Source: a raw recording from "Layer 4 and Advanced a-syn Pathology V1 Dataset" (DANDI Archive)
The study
Alpha-synuclein preformed fibrils, which seed Lewy-like aggregates, were injected into mouse primary visual cortex (V1), and neuronal calcium was imaged there in vivo: layer 4 at 3-6 months after injection, and other mice at a later stage.

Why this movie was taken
It is one of many runs collected to follow V1 activity; it was not chosen for its content and may be uneventful. Live Scnn1a-Cre:GCaMP8s mouse 1269, 3 months after injection; fibrils or control is not stated. The run is labelled DG, read as drifting gratings; stimulus times are not stored. Two-photon imaging of GCaMP8s, mainly in layer 4 excitatory neurons, brighter when they fire; aggregates are not labelled. Left: fluorescence, fixed contrast. Right: same field, rise above each pixel's 30th percentile in this clip, 0% (black) to +75% (white); fine speckle is noise, embossed edges are tissue motion. Excerpt of raw frames 543-1142 of 1500 (10 Hz), 4 averaged per frame: 150 frames, 0.4 s apart, 0-59.6 s. Rigidly aligned, smoothed, downsized; bleaching not corrected. Scale not recorded; the view may be rotated or mirrored.

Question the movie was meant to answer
During a visual stimulation run, which labelled V1 cells, if any, change in calcium signal, when, and where in the field?

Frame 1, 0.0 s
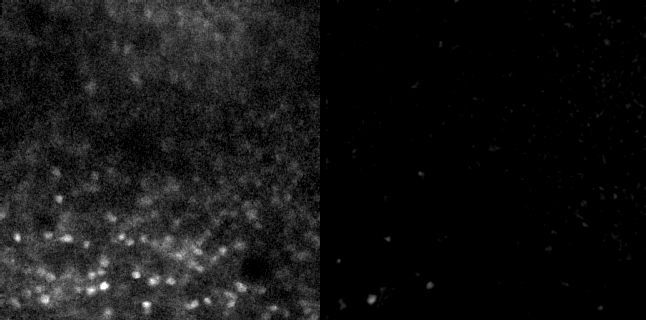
These are excitatory neurons of layer 4 in mouse V1, the main cortical target of visual thalamic input. They pass that drive to neighbouring layer 4 cells and up to layer 2/3, while local inhibitory cells, unlabelled here, keep firing sparse. When a neuron spikes, voltage-gated channels admit calcium; GCaMP8s binds it and brightens quickly, then fades over some hundreds of milliseconds as calcium is cleared. Each 0.4 s frame therefore reports recent firing, not single spikes. Drifting gratings would be expected to recruit mainly cells tuned to the orientation and direction shown. Alpha-synuclein seeds could disturb this by altering synapses or excitability, but this mouse's treatment is not stated.

At the start the network is mostly quiet. Sharply labelled somata crowd the lower part of the field, while the upper part holds fewer, blurred cells, probably because the plane leaves the densely labelled layer there or expression is weaker. The round dark gap among the somata is probably a blood vessel. Most bright somata barely exceed their own baseline, so their brightness reflects resting calcium and indicator level. Only a few scattered cells, the strongest near the lower left edge, show a modest calcium rise; whether a grating is on cannot be told.

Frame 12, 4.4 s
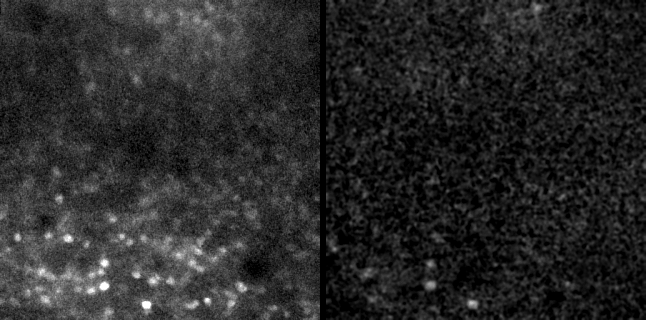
A few layer 4 neurons keep firing while most of their neighbours stay near baseline. The bright soma in the lower cluster stays raised from 0.8 s to 4.4 s, and the cell just above it from about 1.6 s. That outlasts a single GCaMP8s transient, so they are probably spiking repeatedly. A third cell, near the lower edge, is raised by 1.2 s, falls back almost to baseline by 3.2-3.6 s and is active again at 4.4 s. The cell near the lower left edge that was active at the start dips, climbs again to a peak near 2.4 s, and has largely faded by 4.4 s as calcium is cleared.

A small group beside the presumed vessel rises only briefly, around 0.8-1.6 s, suggesting a short burst. These staggered time courses argue against one synchronous burst of somatic firing; differing tuning to a grating or spontaneous firing could produce them.

The tissue between the somata also changes as a whole: its signal climbs by roughly 15% between 0.4 and 1.2 s, holds for about two seconds, falls back at 3.6 s and returns by 4.0 s. This is a smooth cycle, not frame-to-frame flicker. It could be summed calcium in dendrites and axons (neuropil) or a shared optical change; one cycle cannot tell them apart.

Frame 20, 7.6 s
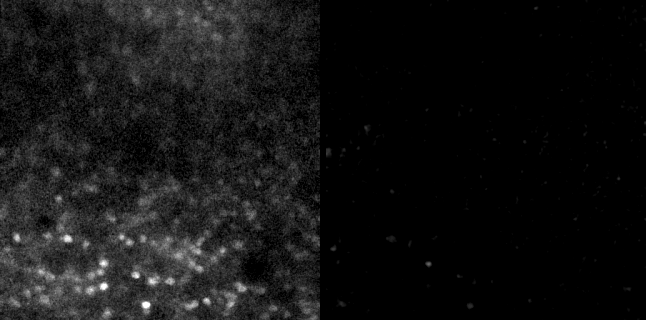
Layer 4 activity passes from one small set of neurons to another. The soma in the lower cluster stays raised until about 6.0 s, suggesting roughly five seconds of repeated spiking. By 6.4 s it has weakened while its neighbour just above rises again, and that neighbour is the stronger of the two through 7.6 s. A soma beside the presumed vessel is active from 4.8 s, and a cell at the upper edge is modestly raised around 4.8-5.6 s. On the left side, one cell peaks near 6.0 s and another closer to the edge near 6.4 s, along with a brief rise in the lower left corner. Such a handover could reflect cells with different tuning as a grating changes, but independent spontaneous firing fits too.

By 7.2-7.6 s the signal is about 16% down across the whole field, the third such low after 0-0.4 s and 3.6 s, so the lows come about four seconds apart. The fall scales with local fluorescence and the somata stay sharp, which argues against stray light or defocus. Neuropil calcium falling between grating presentations would fit: in layer 2/3 of V1, moving gratings modulate neuropil strongly (PMC5519560). A shared gain change is not excluded. Either way, the later fading of individual cells is partly exaggerated.

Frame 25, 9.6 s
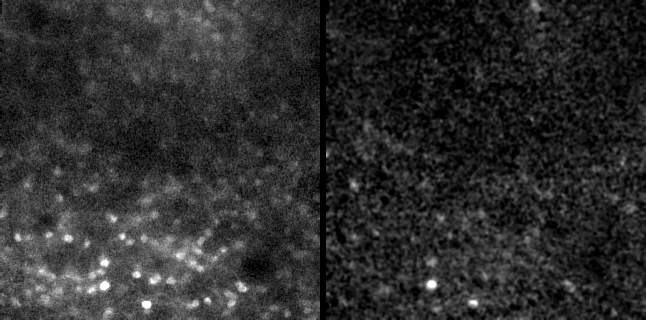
The same small group of layer 4 neurons resumes firing while most of the population stays near baseline. The soma in the lower cluster, which had faded, is only faint at 8.0 s, matches the neighbour just above it by about 8.4 s and keeps climbing to 9.6 s. GCaMP8s rises far faster than this, so the slow climb probably reflects repeated or accelerating spiking whose calcium adds up. The upper neighbour stays only modestly raised, so the earlier handover has reversed. The cell near the lower edge strengthens alongside the lower soma, and a cell toward the left edge joins by 8.8 s. Shared tuning to a returning grating could explain this pairing, but so could common input or spontaneous activity.

The whole field also recovers gradually from its 7.6 s low to slightly above its usual level at 9.6 s, cell-poor tissue included. Coming after lows about four seconds apart, this fits rising neuropil activity at least as well as an instrumental change. The strongest cells rise well beyond it, and the upper-edge cell is already raised at 9.6 s.

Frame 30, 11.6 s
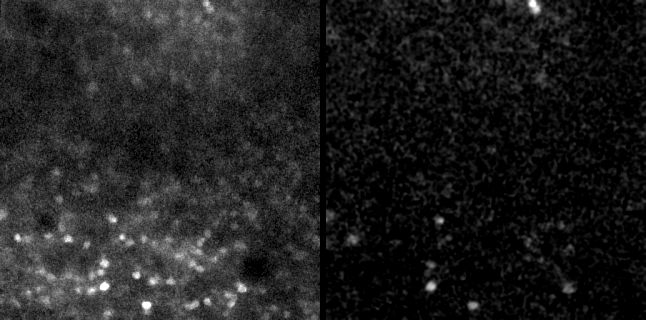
Firing extends from the lower-cluster soma to a cell at the far upper edge, so activity is no longer confined to the densely labelled band. The lower soma holds its peak through 10.0 s, then drops by 10.4-10.8 s, as expected if its spiking slows and calcium clearance takes over. It stays moderately raised from then on, probably with continued firing at a lower rate. The cell near the lower edge stays raised longer and weakens mainly after 10.8 s, so the two are not locked together.

The upper-edge activity comes from two touching cells. They are already raised at 9.6-10.0 s and strengthen to become the brightest spot by 11.2-11.6 s, which suggests sustained spiking. Near the end, a soma at the top of the dense band and one beside the presumed vessel rise modestly, and the lower soma's upper neighbour returns.

The field-wide brightening has mostly gone by 10.4 s, yet these cells stand out, supporting local firing. Changing grating drive or spontaneous activity could explain the new set.

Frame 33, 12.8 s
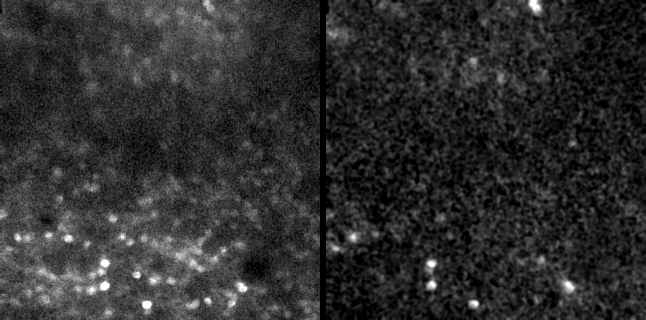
Layer 4 firing now recruits a soma beside the presumed vessel, while several already active cells keep going. That soma climbs from a weak signal at 11.6 s to one of the strongest in the field at 12.8 s. Its growth over three frames suggests repeated spikes whose calcium adds up. A faint streak pointing away from it at 11.6 and 12.8 s may be a calcium-filled dendrite, but noise or slight motion could mimic this.

In the lower cluster, the upper neighbour strengthens from 12.0 s and matches or slightly exceeds the lower soma by 12.4 s, this time with both raised together. A small group near the left edge, one of whose cells had been weakly raised since about 9.6 s, strengthens at 12.4 s as the soma at the top of the dense band fades. The upper-edge cell stays strong, which supports sustained firing rather than a motion artefact.

The background lifts again at 12.8 s, so that frame's last increments are partly inflated. Overlapping drive from a grating is plausible; spontaneous activity remains possible.

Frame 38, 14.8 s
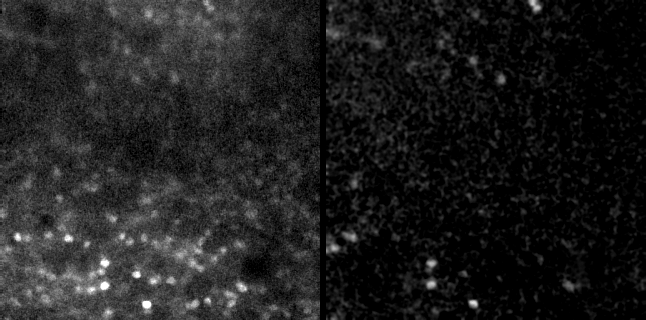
Several layer 4 neurons that were firing together now wind down at different rates, while others hold on. The soma beside the presumed vessel fades stepwise from 12.8 s to a weak signal at 14.8 s. Two seconds is slow for GCaMP8s decay alone, so its spiking probably tapers off rather than stopping at once. A smaller soma just up-left of it rises briefly around 13.2 s and is nearly gone by 14.4 s. The lower-cluster pair and the upper-edge cell stay strong until about 13.6-14.0 s, then weaken, the pair nearly in step.

The cell near the lower edge behaves differently: it dips at 13.2 s, rebounds by 13.6 s and stays strong to 14.8 s, suggesting renewed firing. Two cells in the upper field also stand out from 13.6 s, one still clear at the end.

Background falls from 14.0 s, more on the vessel side, exaggerating losses there, but the cells that stay bright show that firing continues. A grating ending could cause the partial decline, as could spontaneous fluctuation.

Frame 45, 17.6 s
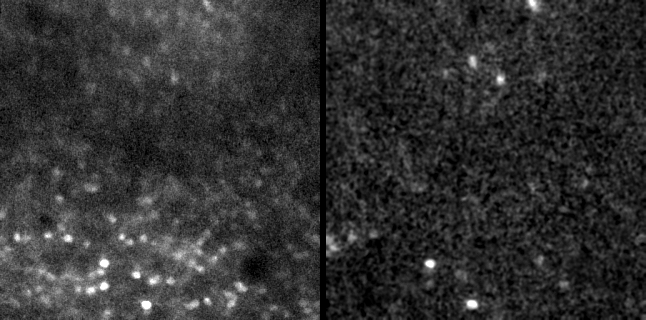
The lower-cluster pair uncouples as layer 4 activity settles on a few neurons. Both cells dim through 15.6-16.0 s, but by 16.8 s the upper neighbour is strongly raised and still climbing, while the lower soma stays only weakly raised to 17.6 s. Their earlier parallel fading therefore did not mean they were locked together; different tuning or inputs could explain the split.

The cell near the lower edge dips at 15.2 s and brightens by 15.6 s while the whole field is low, so its rise is real firing, and it stays strong to 17.6 s, pointing to sustained spiking. A cell toward the left edge, in the dense band, peaks at 16.4-16.8 s and has dropped to less than half by 17.6 s, more like a short burst. In the upper field, one of the two active cells recovers by 16.8 s and the other by 17.2 s, alongside the upper-edge cell.

The field-wide signal reaches another deep low at 15.2-15.6 s and recovers by 16.4-17.6 s, cell-poor tissue included. After lows at 3.6 and 7.6 s and a shallow one near 12 s, the cadence stays close to four seconds. Such regularity suggests neuropil paced by a repeating stimulus, although its timing is unrecorded. Bouts lasting longer than one cycle show that single cells do not simply follow it.

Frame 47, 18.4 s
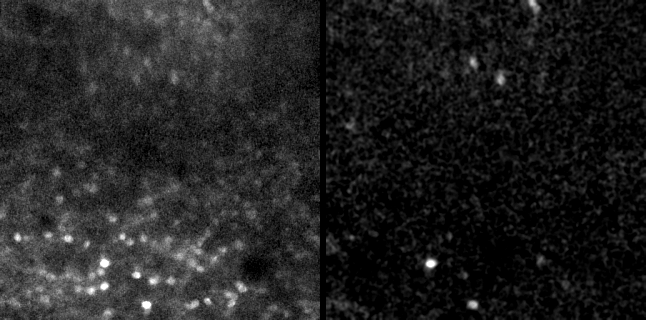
The lower cluster's upper neighbour keeps firing while the cell near the lower edge winds down. The neighbour stays at or near the top of the display range through 18.4 s even as the background falls, so its calcium is probably being replenished by repeated spikes. The lower soma remains close to baseline, which extends the uncoupling of this pair to about two seconds.

The lower-edge cell is still strong at 18.0 s, then drops clearly by 18.4 s, as expected if spiking slows and calcium clearance takes over. The upper-edge cell and the two upper-field cells stay raised but weaker, and the faint group at the left edge of the dense band largely fades.

The background darkens in both steps, across cell-poor tissue too, so these losses are partly exaggerated and do not show the whole network quieting. Unequal decline fits cells with different tuning or inputs, or independent spontaneous firing.

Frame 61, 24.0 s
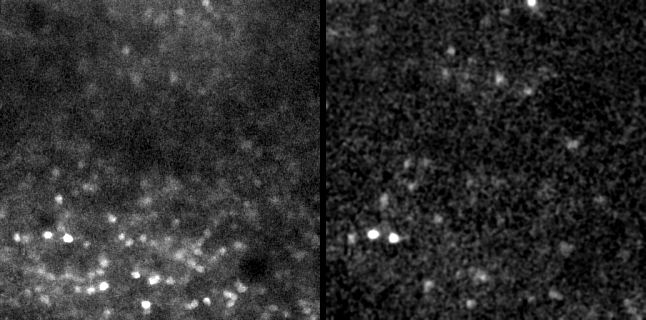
Layer 4 firing moves from the lower cluster to two neighbouring somata in the left part of the dense band. The cluster's upper neighbour weakens by 19.2-19.6 s, stays moderately raised around 20.0-22.0 s, and is near baseline by 23.6-24.0 s, so its long bout of spiking has ended. Before the handover, a cell just right of the cluster peaks near 20.8 s, and one above the left band is raised by 20.4 s and remains so, with a brief dip around 21.6 s.

The new pair is already clear at 22.0 s, the left cell ahead of the right; both ease slightly, strengthen again by 23.2 s although the background falls, and reach the display limit by 23.6 s. That stepwise build points to repeated spiking, with shared input or similar tuning as possible causes. A thin line joining the right-hand cell to the soma above it at 22.0 s may be a dendrite.

The upper-edge cell nearly vanishes at 19.2 s and is strong again by 22.0 s, so it fires in separate bouts. Many more cells are faintly raised at 24.0 s during a background lift. Several, including one in the lower cluster and two low in the dense band, clearly exceed it, so recruitment is broadening.

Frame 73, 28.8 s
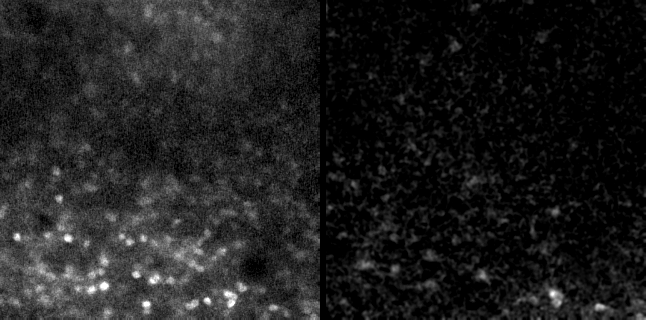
Layer 4 recruitment is at its broadest so far, then most of the active set winds down. Around 24.4-25.2 s about a dozen scattered somata are raised together: the left-band pair, cells above the band, the upper-edge and upper-field cells, the lower-cluster soma, the lower-edge cell, and one low in the band. The tissue between them is also about 10% above its usual level, which fits a shared rise in neuropil or common input, though a shared gain change would add to it.

Both left-band somata stay near the display limit through 25.2 s and then decline together, the left one ahead: it is clearly weaker by 25.6 s and faint by 26.8 s, while the right one fades gradually toward 28.0 s. That slow fall outlasts GCaMP8s decay, so spiking probably tapers off. A cell above the band peaks at 25.2-25.6 s and fades by 28.0 s, and the upper-edge and upper-field cells fade too. A grating ending could explain the shared decline, but so could spontaneous fluctuation.

Two neighbouring somata low in the dense band alternate: one is raised around 24.8 s, the other at 25.6-26.4 s, then the first again from 27.6 s. Of a touching pair near the lower edge, below the vessel's near side, one cell is active from 24.8 to 26.4 s; its partner and the cell to their left join by 27.6-28.0 s, and the pair persists at 28.8 s although the background drops.

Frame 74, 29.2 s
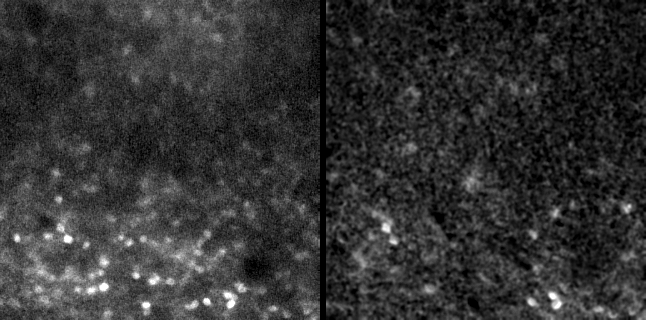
A neuron in the left part of the dense band has probably begun to fire. At 28.8 s its soma barely stood out; by 29.2 s it is clearly brighter in the fluorescence too, well beyond the field-wide lift, and a short tail running up and away from it could be a calcium-filled dendrite. The tissue also shifts slightly downward, however, so a change in focal plane may contribute. The already bright soma just below and to the right gains mainly along its lower edge, which points to motion more than firing, so this is not yet a convincing pair.

Near the lower edge, two touching somata stay raised, consistent with continued spiking, and the cell to their left rises sharply to join them. A soma up-left of the presumed vessel brightens as well. The cell to the pair's right weakens, and so does a soma low in the middle of the band. Those losses oppose the background lift, so reduced firing is likely, though movement could contribute. This mixed turnover does not suggest all somata responding together.

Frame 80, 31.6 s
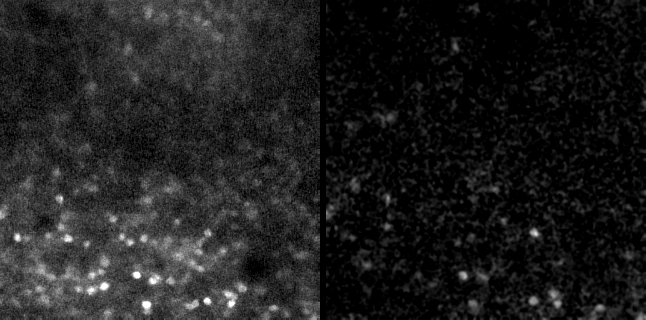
Layer 4 activity passes briefly to one soma low in the middle of the dense band. It is at or below baseline at 29.6 s, reaches the display limit by 30.4-30.8 s while the background is falling, then weakens by 31.2 s and further by 31.6 s. That fast rise and fade suggests a short burst of spikes followed by calcium clearance. Its right-hand neighbour brightens slightly earlier, at 29.6 s, so the two are not synchronous.

The left-band neuron weakens stepwise from 29.2 s but is still moderately raised at 30.0-31.2 s. That persistence makes its onset unlikely to be motion alone. A cell above the band is raised until 30.0 s, then fades. The touching pair near the lower edge stays active through 30.4 s and weakens somewhat afterward, and the lower-edge cell farther left, quiet since about 27 s, is raised again from 30.4 s.

At 31.6 s the signal drops field-wide, yet a soma up-left of the presumed vessel strengthens again and the cell left of the touching pair returns, supporting renewed firing. Scattered bouts like these fit spontaneous activity or differently tuned cells.

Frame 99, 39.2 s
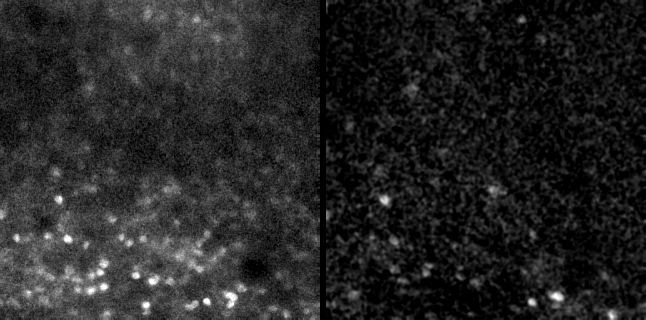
Layer 4 firing keeps rotating through small, mostly separate sets of neurons, and some cells are re-used within seconds. The touching pair near the lower edge is strongest around 33.6-34.0 s, weaker at 36.4-36.8 s and back from 37.2 s, which suggests two bouts of spiking. A soma above the left part of the dense band is strong at 33.6-34.8 s, undetectable at 36.8 s and strong again at 39.2 s. The lower-edge cell farther left has a shorter bout at 32.4-33.6 s.

Between the pair's two bouts, a different set is active at 36.8 s: a soma in the left band, the right-hand member of the low middle pair and a cell in the lower right corner. The cell left of the touching pair joins at 37.2 s. The middle soma has mostly faded by 38.0-38.4 s, the left-band soma follows by 39.2 s, and the corner cell persists, so it probably keeps spiking longer.

The field-wide signal has lows at 32.0-32.4 s and 35.2 s, cell-poor tissue included, continuing the roughly four-second cadence, then stays low until 36.8 s. The 36.8 s set exceeds that low background, supporting real firing. Fluctuating neuropil drive, perhaps from a recurring grating, fits the lows; the staggered somata could be tuned cells or spontaneous bouts.

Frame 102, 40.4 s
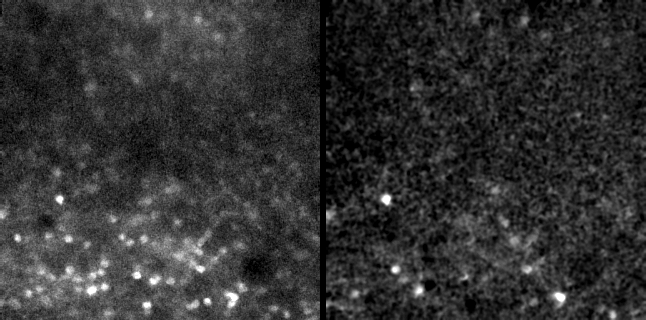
Layer 4 firing persists in two already active spots while new cells join on the left side and beside the presumed vessel. The soma above the left part of the dense band climbs to the display limit by 40.0 s and stays there, so its second bout probably involves repeated spiking. The touching pair near the lower edge also stays strong, whereas the cell to its left weakens by 39.6 s.

Low on the left, one soma strengthens from 39.6 s and a second, below and to its right, by 40.0-40.4 s. The second cell's right-hand neighbour falls below baseline. Opposite firing changes are possible, but a small focus shift could contribute. Up-left of the vessel, two cells rise by 40.0 s and another by 40.4 s, alongside a streak that may be a dendrite.

The background lifts by about 7% at 40.4 s, cell-poor tissue included, after only a shallow low near 39.2 s. Neuropil activity is a likely source, though a shared gain change would look similar. Staggered onsets of the somata fit differently tuned cells or spontaneous firing.

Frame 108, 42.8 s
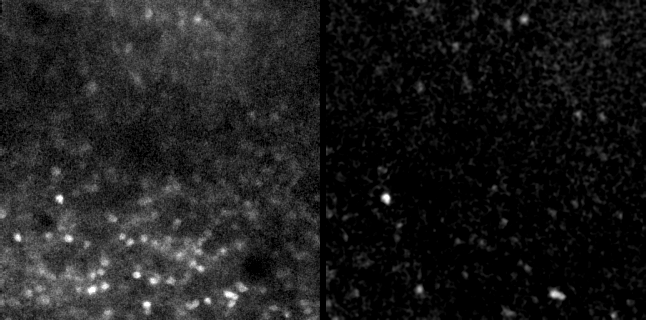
Two touching somata up-left of the presumed vessel fire a brief joint bout while longer-lasting activity continues elsewhere in layer 4. One is already raised at 40.4 s. Its partner joins by 40.8 s, and both peak around 40.8-41.2 s before fading to almost nothing by 42.8 s. Rising together suggests shared input or tuning, though signal spilling between touching cells could contribute. A few weaker neighbours fade over the same period.

A soma just inside the upper edge, distinct from the upper-edge pair active earlier, peaks near 41.2 s and weakens slowly; a second one, farther along that edge, is briefly raised at 40.8-41.2 s. The earlier upper-edge cells stay quiet. Low on the left, the first soma weakens by 41.2 s, while the second peaks at 40.8 s and then declines.

The soma above the left band stays near the display limit throughout, and the touching pair near the lower edge remains strong. Both outlast GCaMP8s decay, so they are probably still spiking. The whole field is about 9% above its usual level at 40.8 s, as the local bouts peak, and falls to about 6% below it by 42.8 s, cell-poor tissue included. This exaggerates the final fading; the persistent cells show that firing has not ceased.

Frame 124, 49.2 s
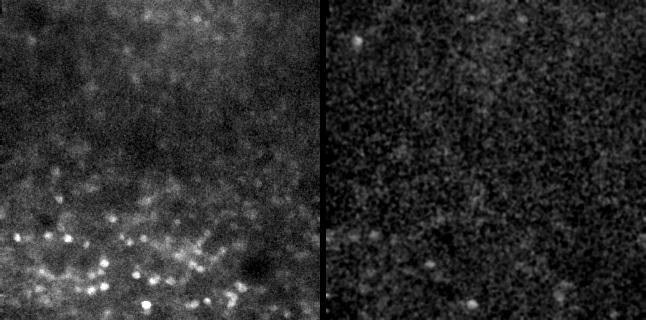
Layer 4 firing passes from the two long-active spots to a soma in the left band, then to scattered others. The soma above the left band and the touching pair near the lower edge weaken through 43.2-44.8 s during a field-wide low, recover partly together at 45.6 s, and are faint by 46.8 s, so their sustained spiking is probably ending. The left-band soma is weakly raised at 44.8 s and reaches the display limit at 46.0 s, with a smaller rise in a cell above it and in the bright soma to its left. It nearly vanishes by 47.2-47.6 s and returns at 48.0-48.4 s, against a low background, suggesting two bouts, then weakens by 49.2 s.

Two cells just inside the upper edge are raised from 44.0 to 46.0 s. The lower-edge cell left of the touching pair, active early in the movie, fires again from 48.0 s and weakens slowly. At 49.2 s an isolated cell near the upper left corner becomes one of the strongest, probably starting a bout.

The field-wide lows at 43.6 s and 47.2 s, each about 15% down, come roughly four seconds apart like earlier ones and leave the somata sharp. That fits paced neuropil activity better than random focus changes. Staggered somatic bouts still fit either grating tuning or spontaneous firing.

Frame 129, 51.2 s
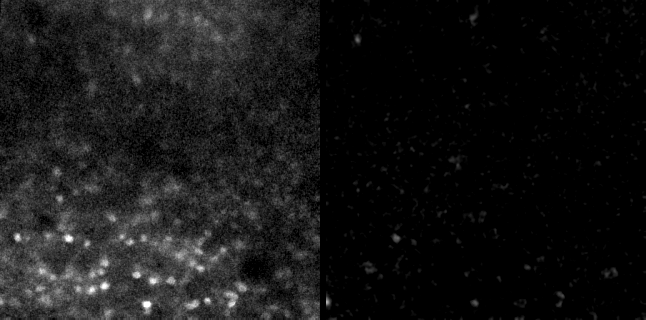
Layer 4 firing passes between two neighbouring somata in the left part of the dense band. The left one, still raised at 49.2 s, fades by 50.4 s. Its right-hand neighbour is faint at 50.0 s, visible at 50.4 s, clear at 50.8 s, and still stands out at 51.2 s despite a field-wide drop, supporting real firing and suggesting repeated spikes. Separate inputs or tuning could explain the exchange; slight tissue motion may contribute.

A cell just inside the upper edge, one of the two raised at 44-46 s and not the upper-edge pair of the early bouts, fires again at 50.0 s, then weakens. The isolated upper-left cell stays raised but below its 49.2 s level, so it probably keeps spiking at a lower rate. The brightest lower-edge soma winds down after 49.6 s, and a lower-cluster soma fades by 50.4 s. Two cells above the band stand out mainly at 50.8 s, too briefly to establish a bout.

The drop at 51.2 s includes cell-poor tissue and comes four seconds after the 47.2 s low, so it continues the same cadence and probably reflects neuropil more than defocus. It does not show the somata falling silent. Single-cell tuning and spontaneous firing remain indistinguishable.

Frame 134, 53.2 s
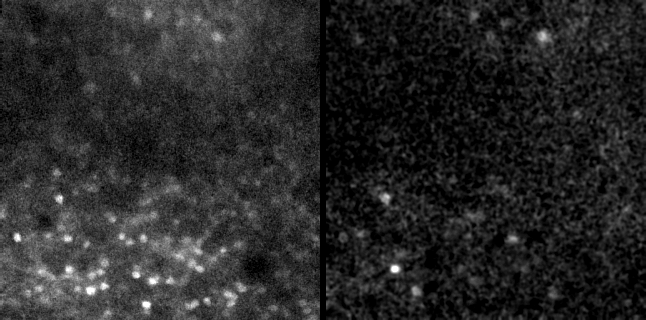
Layer 4 firing passes from the left-band soma to one directly below it, low on the left, and a few scattered cells join later. The left-band soma fades by 51.6 s and is near baseline by 52.0 s, even as the background recovers, so its bout has probably ended. The lower soma was not detectable at 51.2 s. It is clear at 51.6 s, reaches the display limit by 52.0-52.8 s and is still there at 53.2 s. That fast onset and hold of well over a second suggest a burst followed by continued spiking.

A soma at the top of the dense band, toward the vessel, rises modestly from 52.0 s. An upper-field cell and the soma above the left band strengthen at 52.8-53.2 s, and a cell below and to the right of the leading soma appears by 53.2 s. The isolated upper-left cell fades.

The background lifts over the last frames, inflating the late gains, but these cells exceed it. The staggered onsets still fit either differing tuning or spontaneous firing.

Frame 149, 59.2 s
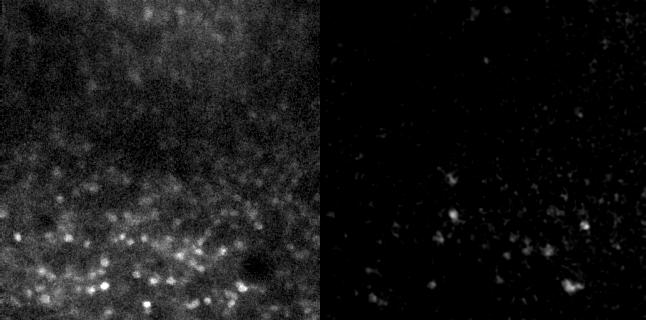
Layer 4 firing moves from the low-left soma to the lower left corner, then to the upper part of the dense band and the vessel's border. The previous leader has lost more than half its signal by 54.0-54.4 s. The corner soma is quiet at 54.0 s and at the display limit by 54.4 s; it holds there to about 55.6 s, then fades unevenly, suggesting a bout of spiking followed by tapering firing and calcium clearance.

At the top of the band, one soma peaks at 55.2 s with a weaker touching neighbour, fades by 57.6 s and rises again at 58.8 s, a second bout. A cell just above it peaks later, at 56.0 s, and declines slowly, probably through tapering spiking. Two somata toward the vessel are clearest at 56.0-57.2 s. A soma just below the vessel is up by 55.6 s and holds to 59.2 s, and one just above the vessel joins at 58.4-58.8 s.

The field stays high from 53.2 to 58.8 s, without a clear low near 55 s, while many somata are active. It then drops 12% at 59.2 s, cell-poor tissue included, about eight seconds after the 51.2 s low. The top-of-band and vessel-side somata still stand out, so firing continues. Staggered onsets leave grating-driven and spontaneous firing of single cells unresolved.

